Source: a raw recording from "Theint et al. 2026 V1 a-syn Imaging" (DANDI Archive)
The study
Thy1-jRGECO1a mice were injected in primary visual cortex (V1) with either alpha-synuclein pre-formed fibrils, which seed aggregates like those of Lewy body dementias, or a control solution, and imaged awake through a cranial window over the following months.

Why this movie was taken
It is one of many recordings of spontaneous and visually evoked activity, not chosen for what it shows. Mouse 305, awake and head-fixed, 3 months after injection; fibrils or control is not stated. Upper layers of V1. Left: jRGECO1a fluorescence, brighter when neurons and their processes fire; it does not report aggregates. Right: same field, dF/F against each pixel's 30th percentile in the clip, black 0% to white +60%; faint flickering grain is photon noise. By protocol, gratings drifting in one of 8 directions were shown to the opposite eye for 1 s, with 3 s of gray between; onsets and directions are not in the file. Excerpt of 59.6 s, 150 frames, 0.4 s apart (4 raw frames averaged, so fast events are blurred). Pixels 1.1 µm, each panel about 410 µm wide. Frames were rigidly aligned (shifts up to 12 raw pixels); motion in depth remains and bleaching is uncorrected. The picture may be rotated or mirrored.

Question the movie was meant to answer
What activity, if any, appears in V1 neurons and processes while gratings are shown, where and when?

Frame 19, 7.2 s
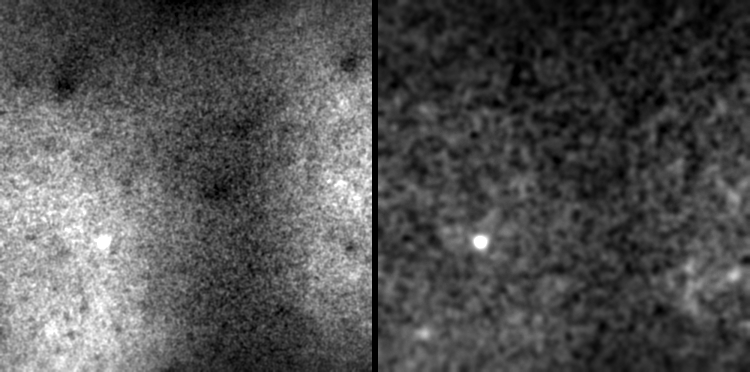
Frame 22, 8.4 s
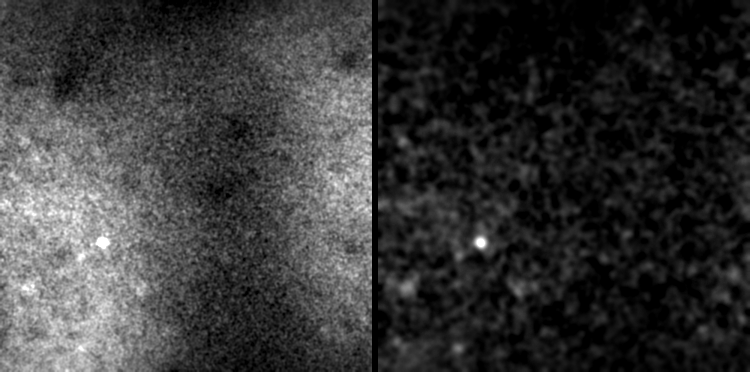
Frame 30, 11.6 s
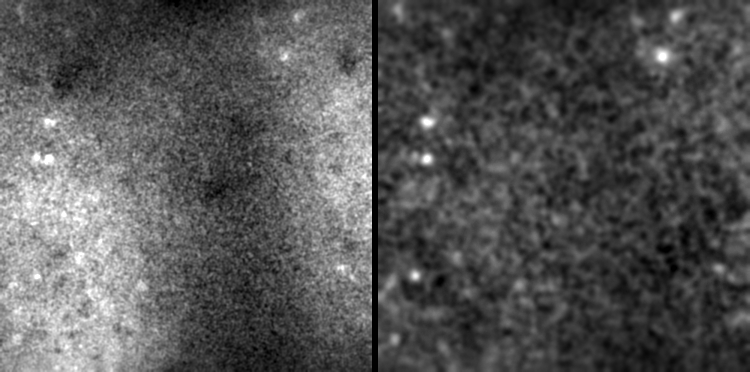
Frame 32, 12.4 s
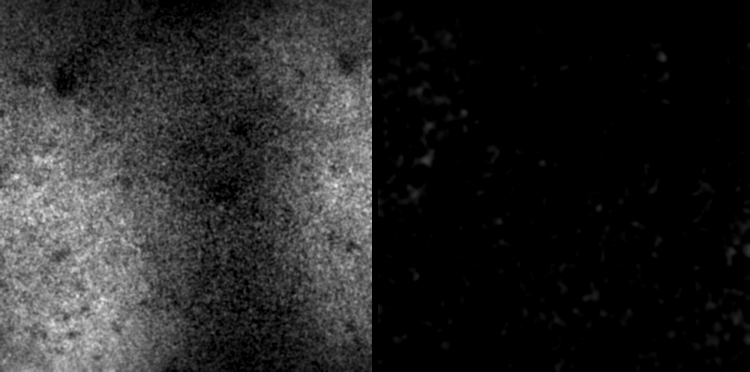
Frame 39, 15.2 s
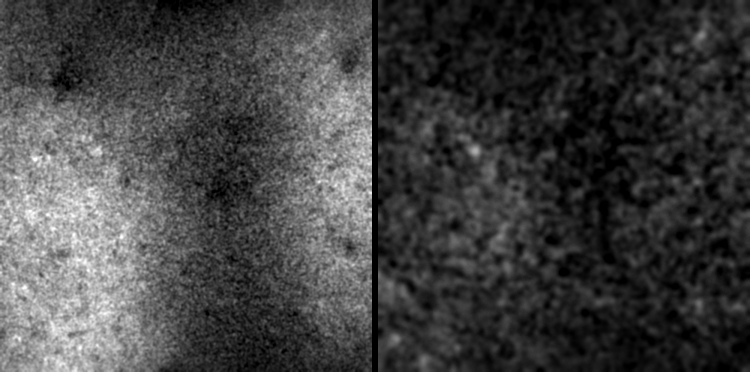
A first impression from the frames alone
One neuron starts five of its six clear bouts at the same phase of the 4 s stimulus cycle. Frames and notes: bouts start at 7.2, 23.2, 39.2, 51.2 and 55.2 s, and briefly at 42.0 s. The notes called 51.2 s off schedule because it breaks the 16 s spacing. Yet 7.2, 23.2, 39.2, 51.2 and 55.2 s all leave the same remainder (3.2 s) when divided by 4 s, so only 42.0 s is off phase. If six onsets fell independently in ten 0.4 s bins, five or more sharing a bin would have a chance near 0.0005; this is post hoc and the cell was chosen for being conspicuous. Inference: the cell is grating-driven with a nearly fixed delay, answers one axis most reliably (16 s spacing, if directions came in fixed order), and sometimes answers another direction (51.2 s).

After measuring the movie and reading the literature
One V1 neuron probably follows the grating clock
In one minute of moving stripes a single visual-cortex neuron brightened six times, five of them starting within 0.4 s of the same point of the four-second stimulus cycle; in the dark the same cell was just as active without that schedule, which probably means an ordinary stripe-tuned cell, though stimulus times are missing and the evidence is one short clip.

What could not be tested comes first: stimulus onsets and directions are not in the file, so latency, tuning and direction order are inferred, and two measurements ran against the grating reading. When the whole-field signal is regressed out, the cell's 4 s lock is no longer significant (p=0.30), and the difference in field-wide locking between gratings and dark in this mouse is not significant either.

The observation itself is real. The element is a neuronal cell body, a faint ring that fills in when active, rising about 50 points above its surround without image shift. It has six clear bouts, and five begin within one 0.4 s frame of phase 3.2 s in a 4 s cycle; the exact bin holds four or five, depending on how the third bout is timed. The quoted 0.0005 is too strong: allowing any period from 2 to 8 s gives 0.016, and tests on the whole trace give 0.014-0.023. The cell was picked because it was conspicuous.

For visual drive: the same neuron, found in the black-screen recording of the same field, is at least as active (26 frames against 18) but unlocked (p=0.96). During gratings the other 25 cells also keep a 4 s rhythm (107 onsets, p=0.003), and 13 of 26 cells reach p<0.05, against 0 of 22 in the dark. The neuron's two largest autocorrelations are at 32.0 and 16.0 s, which survive global regression (0.65 and 0.52) and a shuffle of whole cycles (joint p=0.001).

A 32 s repeat fits eight directions in fixed order. Mouse 13, under the same protocol, shows this sharply (mean r=0.48 at exactly 32.0 s). Mouse 329 does not, and the other cells here show it only weakly (0.11). A black-screen movie also peaks weakly at 32 s (0.05). Of six direction slots seen twice in this clip, the neuron answered twice in two, once in one and never in three, so the axis reading is about even odds.

Averaging and excerpting could not create the spacing, but 60 s gives only two repeats per direction. Monitor light or motion does not explain one soma; arousal cannot be checked. Its late phase is shared by 40 of 107 onsets of other cells, so no special delay is claimed.

The source paper could not be opened. Tuned grating responses in Thy1-jRGECO1a V1 cells are already published. The claim covers one neuron in one movie and says nothing about alpha-synuclein, since the group is not stated. Ordinary finding, probably grating-driven (75%).

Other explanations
1. Spontaneous bouts matching the clock by chance (about 15%). For: as active in the dark, chosen post hoc, p only 0.014-0.023. Against: 16 and 32 s structure (p=0.001 jointly), which however rests on one or two repeats and was also found post hoc.

2. Whole-field state (arousal, running) rhythmic at 4 s, with the cell following it (about 8%). For: neuropil peaks at 3.2-3.6 s, and the cell's lock is not significant after global regression (p=0.30). Against: 88% of its variance remains, and the 16/32 s lags are unchanged; it answers 5 of 14 cycles. No behaviour record, so not testable.

3. Light leak or z-motion (about 2%). For: dim areas share the global fluctuation (relative slope 0.80-1.09), and z-motion is uncorrected. Against: a local rise of about 50 points in one soma, no xy shift, no 4 s rhythm in template correlation.

Global 0.25 Hz power is not good evidence for any of these: its ratio to the local spectrum is 18 here and 71 in mouse 13, but 10.8 in black-screen mouse 342, more than in grating mouse 329 (6.1).

4. Stimulus-offset or late response instead of onset response (undecided within the driven explanation). The cell's phase is later than the commonest onset phase of the other cells (2.0 s), but 40 of their 107 onsets fall at 2.8-3.6 s too, against 49 at 1.6-2.4 s, so its timing is not unusual.

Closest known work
Nearest: PMC6181368 (opened): Thy1-jRGECO1a mice, V1 two-photon, gratings in 8 directions, tuned single-neuron responses. Same indicator, area and response; differs in anaesthesia, no fibrils, known onsets. What is left as new: only this example, seen with the same cell in the dark; no new principle.

PMC4338011 (opened): V1 neurons awake and anaesthetised, spontaneous activity before gray and gratings in 8 directions, preferred and null direction responses. Different dye, no dark condition.

PMC7092962 (opened): grating responsiveness and selectivity by depth in mouse V1, 5020 of 6720 neurons responsive.

PMC8643497 (opened): fibril-seeded mice, but somatosensory cortex and whisking.

PMC9981605 (not opened, listing only): random or predictably rotating grating sequences.

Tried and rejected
Came out against or null: 4 s lock after regressing out the whole field, p=0.30; gratings-minus-dark difference in field-wide R, bootstrap over cells -0.06 to 0.30 and over cycles -0.13 to 0.32. Phase-fold variance: F=1.25 at 4 s, with 4.8, 5.2, 6.0 and 8.0 s slightly higher. Rayleigh p=0.03-0.17. Population lag-8 test here p=0.09, mouse 329 no population lock. Two repeated direction pairs by chance p=0.075. Global 0.25 Hz power is also raised in a black-screen movie. For: cells with both 16 and 32 s autocorrelation above 0.4 number 2 of 26 here, 0 of 22 and 0 of 35 in the dark movies; which two was not printed. The first registration script failed and was rerun.

Processing: 4-frame averaging makes bins of 0.4 s, exactly a tenth of the 4 s cycle, so onset times are quantised and a shared bin means agreement to about 0.4 s; it cannot create the spacing. The excerpt (15 cycles of the 150 s recording) limits repeats to about two per direction and could by luck show a good stretch. Rigid alignment, the percentile baseline and display clipping cannot produce a 4, 16 or 32 s rhythm in one soma.

